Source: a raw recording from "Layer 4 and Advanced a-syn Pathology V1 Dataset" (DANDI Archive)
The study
Alpha-synuclein preformed fibrils, which seed Lewy-like aggregates, were injected into mouse primary visual cortex (V1), and neuronal calcium was later imaged there in vivo. Scnn1a-Cre:GCaMP8s mice were imaged 3-6 months after injection to follow layer 4; Thy1-jRGECO1a mice served for advanced pathology.

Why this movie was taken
It is one of many recordings collected to follow V1 activity, here a spontaneous run in live mouse 1271 at 6 months. The file does not say whether this mouse got fibrils or was a control. Two-photon imaging shows GCaMP8s, a calcium indicator targeted mainly to layer 4 excitatory neurons; it brightens when they fire and does not label aggregates. Left: fluorescence, fixed contrast. Right: same field, rise above each pixel's 30th percentile in this clip, 0% (black) to +126% (white); fine speckle is noise, embossed edges are tissue motion. The clip is 600 of 3000 raw frames (10 per s), averaged by 4: 150 frames, 0.4 s apart, 0-59.6 s of clip time. Frames were rigidly aligned (largest shift 5 px) and smoothed; bleaching was not corrected. Averaging blurs fast events. Scale and depth are not recorded; the picture may be rotated or mirrored.

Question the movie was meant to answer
What calcium activity, if any, occurs in this V1 field during a spontaneous run, where and when, and how is it distributed across cells?

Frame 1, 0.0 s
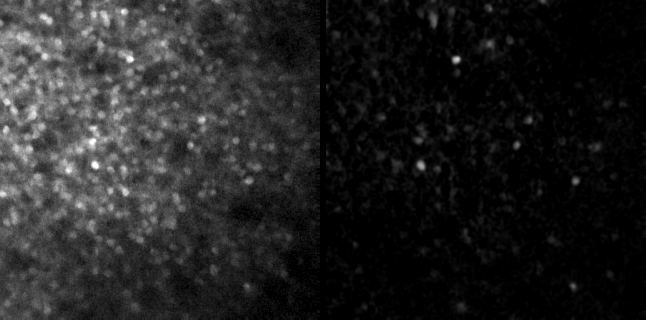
This field holds hundreds of densely packed, small neuronal cell bodies in mouse V1, most of them probably layer 4 excitatory cells, because Scnn1a-Cre directs GCaMP8s mainly to them. In V1 generally, these cells receive thalamic input and strong recurrent excitation, and they pass activity mostly to layer 2/3, while local inhibition keeps firing sparse. When a neuron spikes, calcium enters through voltage-gated channels and binds GCaMP8s, so the soma brightens quickly and then dims as calcium is pumped out. The run asks how this circuit fires spontaneously. Fibril-seeded synuclein pathology could alter that firing, but this mouse's treatment is unknown and aggregates are not labelled.

At this moment the network is mostly quiet. A few scattered, soma-sized cells stand well above their own baselines, two of them strongly, while most neighbours stay near theirs; activity is therefore sparse and cell-specific, with no sign of a population-wide burst. Several somata that look bright in raw fluorescence show little rise, so resting brightness reflects expression and focus as well as calcium. The labelled population fades toward one side, probably from uneven expression, depth or illumination, so silence there is harder to judge. One frame cannot tell whether the active cells are starting or ending their transients.

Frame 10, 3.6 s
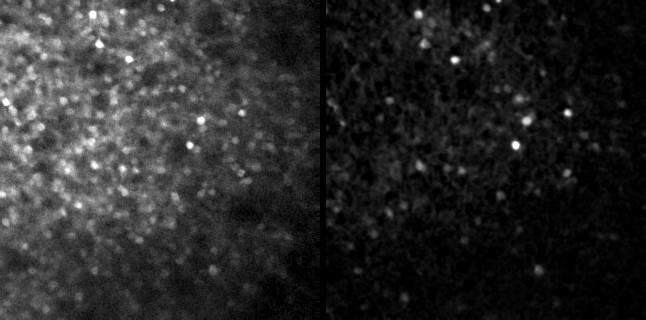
The network moves from a near-silent lull into a rising bout of activity, with cells joining one after another. Of the two cells most active at the start, one dims until about 2.4 s, as expected when firing stops and calcium is cleared, stays low to 3.2 s, then climbs back to roughly its starting level by 3.6 s, so it has probably fired anew. The other stays bright throughout; because GCaMP8s signals usually decay within about a second, it is probably firing repeatedly.

After the quietest moment, near 1.6 s, a mid-field neuron brightens sharply by 2.4 s and stays high. Two cells toward the dimly labelled side follow by 3.2 s, and by 3.6 s a neighbour of the mid-field neuron and others farther away have brightened strongly. A faint, mesh-like rise now also spreads between somata, suggesting shared activity in axons and dendrites, though slight focal movement could contribute.

The active cells are scattered among quiet ones, so common input, perhaps thalamic or arousal-related, may be recruiting only the most excitable. Local recurrent excitation could also contribute; the sequence alone does not show that one cell drives another.

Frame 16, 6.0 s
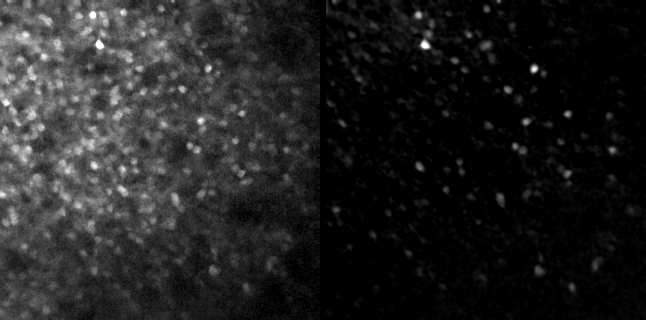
The bout peaks at about 4.0 s, then breaks up into a turnover of active cells rather than recruiting the whole population. By 4.0 s three more neurons have brightened sharply. One falls to about half by 5.2 s and lower still by 6.0 s, consistent with a burst followed by tapering firing and calcium clearance. The other two stay bright to 6.0 s, probably because they keep firing. Meanwhile the brightest mid-field neuron of 3.6 s fades gradually over about 2 s, slower than GCaMP8s usually decays, so its firing probably tapered rather than stopped at once.

Another cell peaks only near 5.2 s, and a few others rise weakly as late as 5.2-6.0 s. The mesh-like signal between somata weakens after 4.0 s, which fits a shared input that briefly raised excitability and then waned, leaving cells to fire on different schedules. Tissue movement at 4.8 and 6.0 s makes the faintest rises and the background drop less certain.

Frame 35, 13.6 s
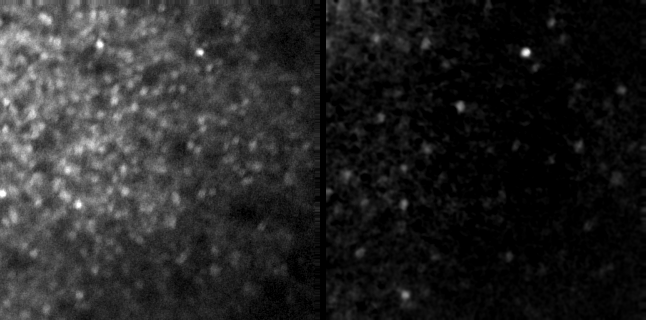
Activity passes from the cells of the first bout to a different sparse set. The strongest persistent neuron stays high through 12.0 s, then dims steadily to well under half its peak by 13.6 s, so its prolonged firing has probably slowed or stopped. Two cells active at 6.0 s dim by 7.2 s and brighten again by 8.4 s, along with a third cell that had been only weakly raised. Renewed bursts fit this better than slow calcium clearance, and they may reflect another brief rise in shared excitation.

At 11.6 s a previously quiet neuron switches on strongly beside one of these fading cells and stays bright. A mid-field cell peaks near 12.0-12.4 s but has largely faded by 13.6 s, a briefer burst. Intrinsic adaptation, inhibition or changing input could drive this turnover.

The mesh between somata waxes and wanes, and somata blur at 13.6 s. Focal movement may therefore hide weak responses then, and the earlier shared-input reading of the mesh is less secure.

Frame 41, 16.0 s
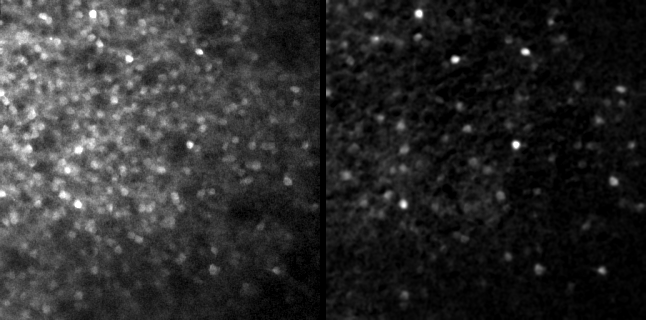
The network drops into a short lull and then begins a second bout, again recruiting a scattered minority of cells. By 14.8 s most cells sit near baseline, and a neuron near the field's edge that was active at 13.6 s has faded. The strongly firing neuron that came on by 12.4 s spans the lull and dims only slightly, so its firing probably persists.

Recruitment is staggered: one neuron starts to rise at 14.4 s and is strong by 15.2 s, a second follows at 15.2-15.6 s, and a mid-field cell rises sharply at 15.6 s. A cell that had stayed moderately active climbs again, and several in the dimly labelled region join, so that region is not silent. Somata were already sharp at 14.8 s, so refocusing alone does not explain these later rises.

Clustered onsets over about 1.5 s suggest a shared rise in excitability, perhaps from thalamic, recurrent or arousal-related input. The mesh returns at 15.6 s, which fits, but tissue motion at 16.0 s makes it weak evidence.

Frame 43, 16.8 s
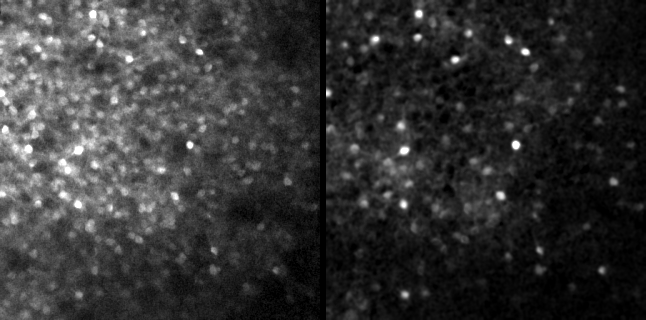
The second bout is still growing: the circuit recruits more scattered neurons while some of those active at 16.0 s drop out. Two cells that were only weakly raised, one in the densely labelled region and one nearer mid-field, climb through 16.4 s to strong signals at 16.8 s, so calcium builds over successive frames, as expected if their firing continues or intensifies. Two others near the upper edge brighten mostly in the last 0.4 s, a more abrupt onset. The strongest mid-field neuron stays bright, probably still firing. Several cells in the dimly labelled region fade, as does one cell there whose close neighbour brightens, so recruitment is cell-specific.

A diffuse rise also spreads between somata, outlining cell bodies that remain dark. Motion embossing is weaker at 16.8 s, so this probably includes real calcium in axons and dendrites, strengthening the case for shared input, although out-of-focus cells could contribute. Most somata still stay near baseline, perhaps because inhibition or high thresholds keep them from firing.

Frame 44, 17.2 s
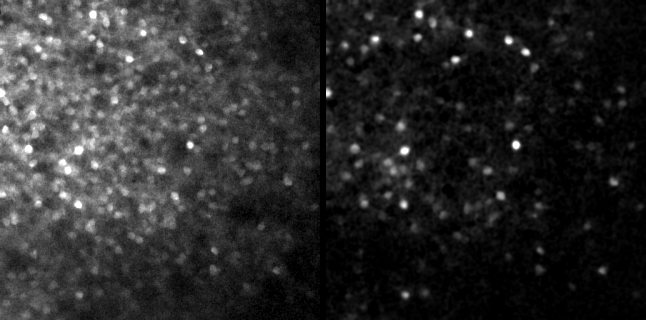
The shared component of the second bout recedes while many of its strongest cells stay active. Within 0.4 s the diffuse rise between somata falls across much of the field, yet the strongest mid-field neuron and several bright cells in the densely labelled region barely change. The bright somata stay compact and sharp, so gross defocus is unlikely, although a slight axial shift could contribute to the drop. A brief volley of shared input to axons and dendrites probably ended, and thin processes generally clear calcium faster than somata. The persistent cells may still be firing, or their somatic calcium may simply be slower to decay.

Recruitment has not stopped altogether: a neuron near the upper edge, only moderately raised at 16.8 s, is now strong, and a cell near it rises weakly. Meanwhile a lower mid-field neuron and one farther down toward the dimly labelled region dim, consistent with slowing or finished bursts. The bout is therefore turning over, near or just past its peak.

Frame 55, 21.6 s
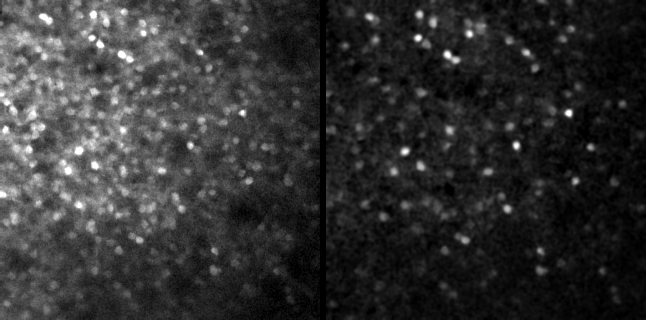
The second bout does not subside but is renewed, with the set of strong cells growing again while its members turn over. About 23 cells are strong at 17.6 s, 36 at 19.2 s, about 25 at 20.0 s and 37 at 21.6 s. The diffuse signal is also higher at 19.2 and 21.6 s than at 17.6 s, but the growth survives when the signal around each cell is subtracted, so it is not only shared haze.

Some earlier participants fade: a neuron at the edge of the densely labelled region loses about half its rise by 18.8 s, one far down in the dimly labelled tissue declines too, and the strongest mid-field neuron dims gradually after 19.2 s, so its firing is probably tapering. Replacements are staggered. A neuron in the densely labelled region rises by 18.0 s and stays bright through 20.0 s, while a cell nearby is strong only around 18.8-19.2 s. Late in the interval, one neuron toward the dimly labelled side builds to a strong signal over 20.0-21.6 s, and another brightens beside a long-active neighbour.

Several other cells dip near 18.4 s and recover together by 19.2 s, which points to renewed firing. Repeated shared drive, thalamic, recurrent or arousal-related, could sustain the bout, with adaptation and inhibition retiring individual cells.

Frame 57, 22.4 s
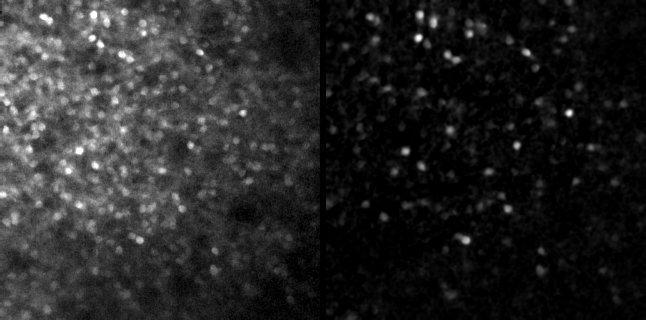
The second bout is now waning across the network, although a few neurons escape the decline. The diffuse signal between somata falls in two steps, at 22.0 and 22.4 s, and many weakly raised cells sink toward baseline with it. Somata remain sharp in raw fluorescence, so gross defocus does not explain the drop, but a slight axial shift could add to it. Shared excitatory drive to axons and dendrites has probably weakened.

Individual cells leave at different speeds. A neuron toward the dimly labelled side loses over half of its rise by 22.4 s, consistent with a burst that has stopped. An adjacent pair in the densely labelled region and a mid-field neuron fade more gradually, as tapering firing would produce.

Against this trend, one of two touching cells lower in the field brightens slightly by 22.4 s, so it has probably fired anew. A neuron near the upper edge brightens at 22.0 s but is back to its earlier level by 22.4 s. A strong cell toward the dimly labelled side barely changes. Cell-specific drive thus seems to outlast the shared component.

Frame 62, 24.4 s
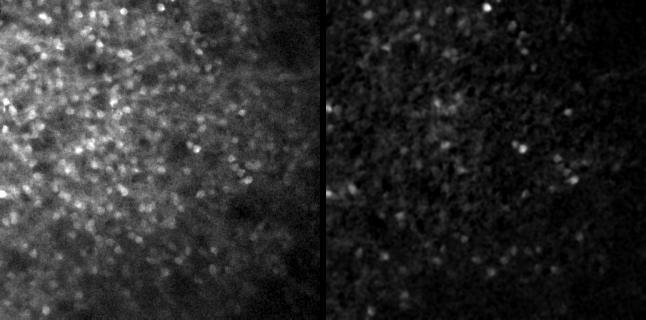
The second bout's neurons appear to fall quiet nearly together, but a change in which cells are in focus probably accounts for part of this. Most bright cells in the densely labelled region hold to 22.8 s, weaken by 23.2-23.6 s and do not recover when the diffuse signal returns at 24.0 s. The same happens across distant cells that had followed different schedules. Over these frames the resting pattern of weakly active cells also changes, more than at any earlier moment in the clip, and some newly visible somata lie right beside lost ones. A slight change of depth fits this, though waning common drive or inhibition could retire cells too. The strong neuron toward the dimly labelled side also declines.

Some cells still appear to fire anew. One toward the dimly labelled side jumps from weak to strong at 22.8 s, then settles at a moderate level from 23.6 s. By 24.4 s a neuron near the upper edge is strong, and so is a close neighbour of a mid-field cell that is fading; these may be real recruitment or cells brought into focus.

The signal between somata rebounds at 22.8 s, vanishes at 23.6 s and returns while most cells decline, so its earlier fall is weaker evidence for lost shared drive.

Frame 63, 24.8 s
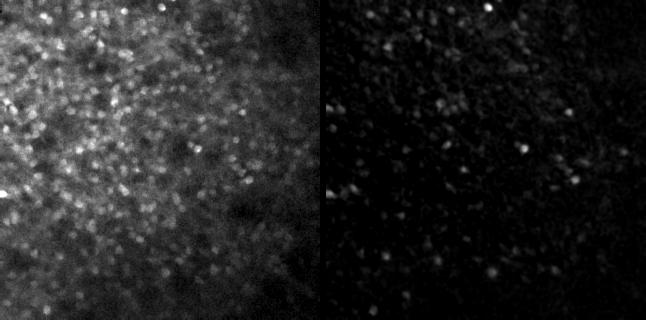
The circuit's diffuse activity drops again while its sparse active neurons largely persist. Over 0.4 s, the signal between somata falls to near baseline through the middle and lower parts of the densely labelled tissue, less so near the upper edge. The strong neuron at that edge, the mid-field cell and several neurons toward the dimly labelled side barely change, so their firing probably continues, although 0.4 s is short enough for slow somatic calcium clearance to contribute. The mid-field cell's fading neighbour dims further, as its burst ends.

A brief loss of shared input to axons and dendrites could produce this split, because thin processes generally clear calcium faster than somata. However, cells shift slightly sideways together and some look stretched, so tissue movement may account for part of the drop and for the small rises in a few weakly active cells. No new strong recruitment is clear.

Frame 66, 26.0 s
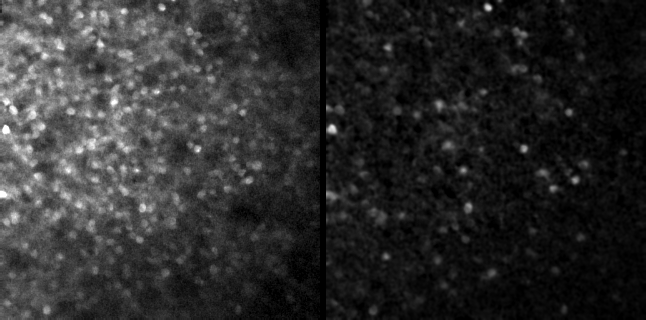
The circuit passes through a brief low near 25.2 s and then starts recruiting again. At the low, the signal between somata almost disappears, while the neuron near the upper edge, the mid-field cell and several cells toward the dimly labelled side remain visible above baseline. Their calcium outlasts the dip, so they are probably still firing.

The diffuse signal returns at 25.6 s and spreads widely by 26.0 s. Within that last 0.4 s, a weakly raised neuron at the edge of the densely labelled region brightens sharply, and a lower mid-field cell that was near baseline switches on. Both also stand out in raw fluorescence, consistent with new spike bursts. Two cells beside a persistent neuron toward the dimly labelled side rise more modestly, while a neuron farther down fades.

Renewed shared input could be pushing a few excitable cells past threshold, although slight refocusing may add to the diffuse rise. Most somata still stay near baseline, so recruitment remains selective.

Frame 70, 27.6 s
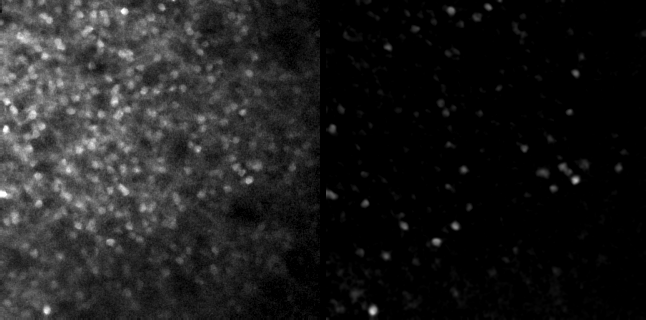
The circuit keeps recruiting neurons one or a few at a time while the cells that opened this episode drop out. The neuron at the edge of the densely labelled region and the lower mid-field cell that switched on by 26.0 s both fade through 26.8-27.6 s, consistent with brief bursts that slowed or stopped.

Meanwhile, a far-down neuron in the dimly labelled region becomes strong by 26.4 s and stays bright, probably through repeated firing. Several cells along the lower margin of the dense region follow: one builds over 26.4-26.8 s, another is strong by 26.8 s, and two more appear at 27.2 s. Their proximity and stagger could reflect local recurrent excitation or shared input, but do not show one driving another. A cluster toward the dimly labelled side also gains active members.

At 27.6 s the diffuse signal collapses almost everywhere, even in weakly labelled tissue. Quiet somata and the gaps between them lose similar amounts of signal, whereas dimmer illumination would take more from the brighter somata. A brief, field-wide drop in activity of axons and dendrites is therefore plausible, because spontaneous neuropil signals in V1 can be coherent over at least 200 µm [PMC5519560]. Movement just before it makes a focal shift an alternative, so the simultaneous dimming of active somata remains weak evidence of reduced firing.

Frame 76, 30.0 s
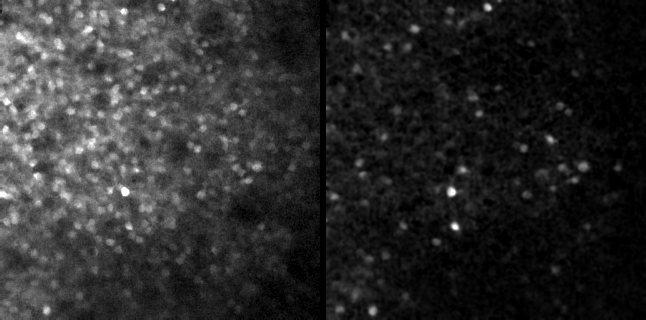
The circuit comes out of the apparent collapse with many of its active neurons still signalling, then recruits a few strongly. The far-down neuron and the cluster toward the dimly labelled side stay visible through the low at 28.0 s, while the diffuse signal returns across much of the field at 28.4 s. The shared signal of axons and dendrites may thus have paused while individual cells kept firing, although tissue movement on either side of the low means a focal shift could also contribute.

Turnover continues: a lower-margin neuron peaks around 28.4-28.8 s and fades, and two mid-field cells peak near 29.2 s and then decline, like short bursts. In the cluster, the strongest cell loses about 40% of its rise between 28.8 and 30.0 s as a close neighbour brightens, so drive differs between adjacent cells.

One lower-margin neuron dims until 29.2 s, then climbs again to a strong peak, indicating renewed firing. By 30.0 s, a nearby, barely raised cell becomes the brightest in the field within 0.4 s, probably through a high-frequency burst. The wider diffuse rise then may reflect shared input, but their proximity does not show that one drove the other.

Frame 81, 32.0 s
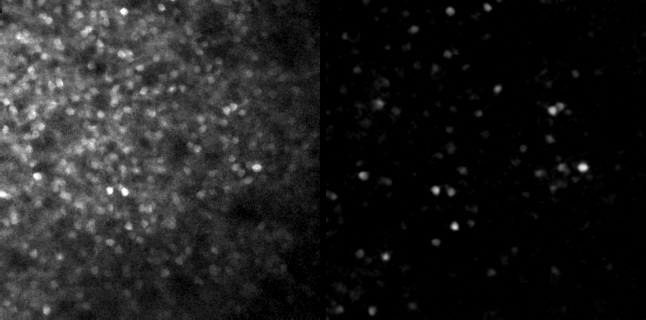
The circuit recruits another scattered set of neurons as its earlier leaders taper. The cell that became brightest at 30.0 s stays high to 30.4 s, then fades over about 1.5 s, so its burst was probably followed by some further firing. Its immediate neighbour, near baseline until 30.8 s, appears at 31.2 s and overtakes it by 31.6 s. Local excitation could link them, but the neighbour may equally have its own input.

Between 30.8 and 31.6 s, distant neurons join too: a pair toward the dimly labelled side, several cells in the dense region, and one near the lower margin. A moderately active cluster member brightens sharply only at 31.6 s. This near-synchrony across the field favours a shared rise in excitability that only a minority convert into strong firing.

At 32.0 s the diffuse signal vanishes everywhere, even in weakly labelled tissue, while somata stay sharp and active cells stay visible. The field-wide loss does not scale with somatic brightness as dimmer illumination would make it. A brief lull in shared axonal and dendritic activity is therefore the likelier reading, with a slight focal change still possible. The strongest cells outlast it, so their firing is partly independent of the shared component.

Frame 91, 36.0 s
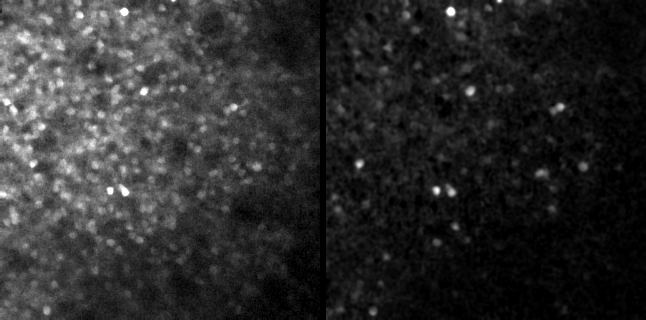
The circuit keeps swapping its active neurons, and adjacent cells follow schedules that are only partly matched. In the close pair at the dense region's lower margin, one neuron climbs to a peak near 33.2 s while the other dims and recovers by 34.0 s. Both then sag at 34.4-34.8 s and rise together at 35.2 s. These rebounds point to renewed bursts, with separate drive at first and a shared push later.

Of the earlier leaders, the strong cluster member toward the dimly labelled side declines slowly, to about half its rise by 33.6-34.0 s, while the neuron below the pair fades after 34.0 s. A neuron in the upper dense region flares at 33.2 s and then weakens, a brief burst.

At 35.2 s several distant cells brighten at once: an upper-edge neuron already moderately raised jumps to a very strong signal, another cell at the upper border switches on, and a mid-field neuron that had been building since 34.0 s becomes strong. The diffuse signal rises in the same frame, which favours a shared input reaching cells of different readiness. That signal spreads widely by 36.0 s without loss of sharpness, yet most somata do not fire strongly with it.

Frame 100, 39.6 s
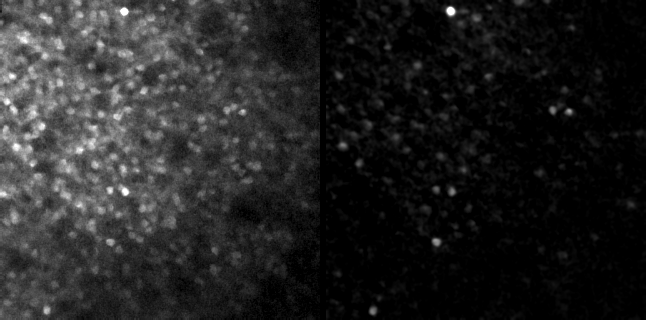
The circuit's second-by-second turnover now tips toward decline, with more strong neurons fading than being replaced. The mid-field neuron that was strong by 35.2 s fades over about 2-3 s, as tapering firing would produce. In the close pair at the dense region's lower margin, one neuron dims from the start while the other peaks near 37.2 s and then declines, again showing partly separate drive. The upper-edge neuron stays intense throughout, so it is probably firing repeatedly.

New activity remains local. Toward the dimly labelled side, activity passes between three adjacent cells: one gives way to its neighbour by 36.8 s, and a third is strongest by 39.6 s. A lower-margin neuron peaks near 37.2 s and is nearly silent by 39.6 s, while another nearby strengthens after 38.4 s. The far-down neuron nearly fades by 37.6 s and rebounds by 38.4 s, indicating renewed firing.

Falling common drive, adaptation or inhibition could thin the active set. Motion embossing at 37.6 and 39.2 s makes the diffuse signal's changes poor evidence for any of these.

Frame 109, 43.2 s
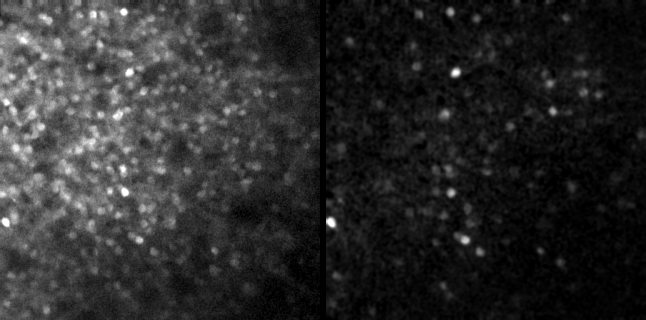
The circuit rallies briefly near 40.4 s, sinks to a deeper lull near 42.0 s, then recruits new neurons again by 43.2 s. In the rally, a close neighbour of the long-firing upper-edge neuron switches on by 40.8 s, holds to 41.6 s and fades to weak by 43.2 s. A mid-field cell follows a similar but faster course, so these distant cells may share input. The upper-edge neuron itself tapers only after 41.2 s. The far-down neuron and a lower-margin neuron are nearly silent by 42.0 s, when only about three cells remain strong; one lower-margin cell stays active throughout, probably through repeated firing.

Later onsets differ in speed. An upper dense-region neuron builds from weak at 42.0 s to strong at 43.2 s, consistent with accelerating spiking. Two lower-margin cells join in sequence. A neuron at the densely labelled edge, at baseline at 42.4 s, becomes among the brightest by 43.2 s, probably after an intense burst. Several cells toward the dimly labelled side rise by 42.4 s.

The diffuse signal rises at 40.4 and again at 43.2 s, with each round of recruitment, and includes weakly labelled tissue. This fits shared input reaching the whole field, though tissue movement near these times leaves that uncertain.

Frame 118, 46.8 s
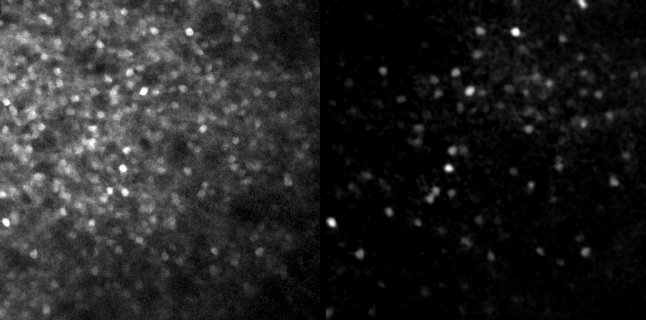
The circuit builds a broad third bout that peaks near 45.6 s, after a slower staggered start. Beside the strong upper dense-region neuron, a previously silent neighbour becomes one of the field's brightest by 43.6-44.0 s and stays strong, probably by firing repeatedly. The first neuron dims, rebounds by 45.6 s and fades again, so the pair has partly separate drive.

Then recruitment accelerates. About 13 cells are strong at 44.4 s, 21 at 44.8 s and 37 at 45.6 s, before falling to 19 at 46.8 s; the rise persists when the signal around each cell is subtracted. A mid-field neuron jumps to an intense level at 44.8 s and stays there, an elongated structure at the upper border lights up (possibly a clipped soma or dendrite), and two touching lower-margin cells join as their neighbour fades. A lower mid-field cell and an upper-edge neuron build more slowly. Such clustered onsets across distant cells favour a shared rise in excitability, which still leaves most somata near baseline.

The neuron at the densely labelled edge stays bright throughout, so sustained firing fits it better than one intense burst. Two lower-margin cells decline by 44.4 s and rebound at 45.6 s. At 46.8 s the diffuse signal drops in dense tissue but lingers toward the upper dimly labelled side, through regional input or a slight focal tilt.

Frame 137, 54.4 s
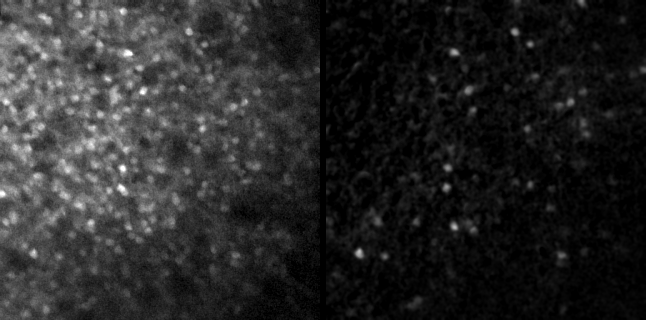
The circuit winds down over about 6 s to one of its quietest states, near 52.8 s, then recruits a few cells again. The leaders leave on separate schedules. The strong upper dense-region neuron loses nearly half of its rise by 48.4 s but lingers at a moderate level. The neuron at the densely labelled edge holds until 48.8 s and has fallen to about half by 50.4 s. The upper-edge neuron stays intense to about 52.0 s before dimming. Such slow declines probably reflect tapering firing, through adaptation or waning drive, since GCaMP8s decay alone is faster.

Replacements are few at first: one dense-region neuron turns on by 49.2 s and fades after 52.0 s, while a neighbour of the upper-edge neuron switches on at 51.2 s and is already fading by 52.0 s, a short burst. The mid-field neuron that had been intense stays raised throughout but weakens steadily.

After the low, a lower neuron that had been moderately active surges to become the brightest cell at 53.6 s. By 54.4 s, another upper dense-region neuron, a lower-margin cell and an adjacent pair toward the dimly labelled side brighten. Compact somata support real recruitment, but motion embossing makes the accompanying mesh unreliable evidence of shared input.

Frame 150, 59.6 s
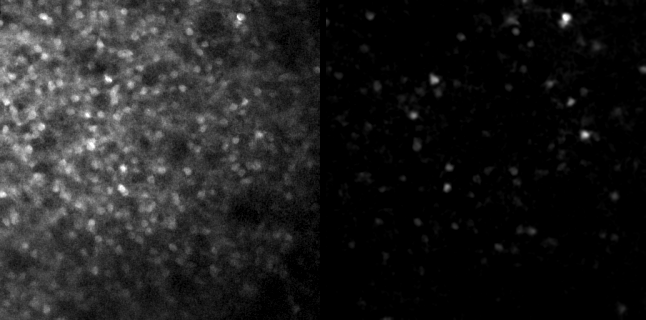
The circuit fires a short burst of recruitment at 54.8-55.2 s, quiets through 56.0-58.4 s, then re-engages some of the same neurons as the clip ends. More cells switch on together at 54.8 s than in any other single 0.4 s step of the clip. One of two close mid-field neurons becomes the brightest cell, then dims gradually, while its neighbour weakens and recovers by 58.0 s. They again appear to have partly separate drive. A neuron toward the dimly labelled side flares to nearly the same level and is down again by 56.0 s. A lower-margin neuron holds through 56.8 s before fading, and another farther down is strong only around 56.0 s.

An upper dense-region neuron, one near the upper border and one toward the dimly labelled side all rise at 54.8-55.2 s, weaken, and are raised together at 59.2-59.6 s. Their joint return suggests common input or shared sensitivity to network state, though two episodes could coincide by chance. The mesh is nearly absent at 59.6 s, so these cells do not need it to fire.

Across the clip, activity stays sparse and rotating, with no burst that includes most of the population; it cannot by itself reveal synuclein pathology.

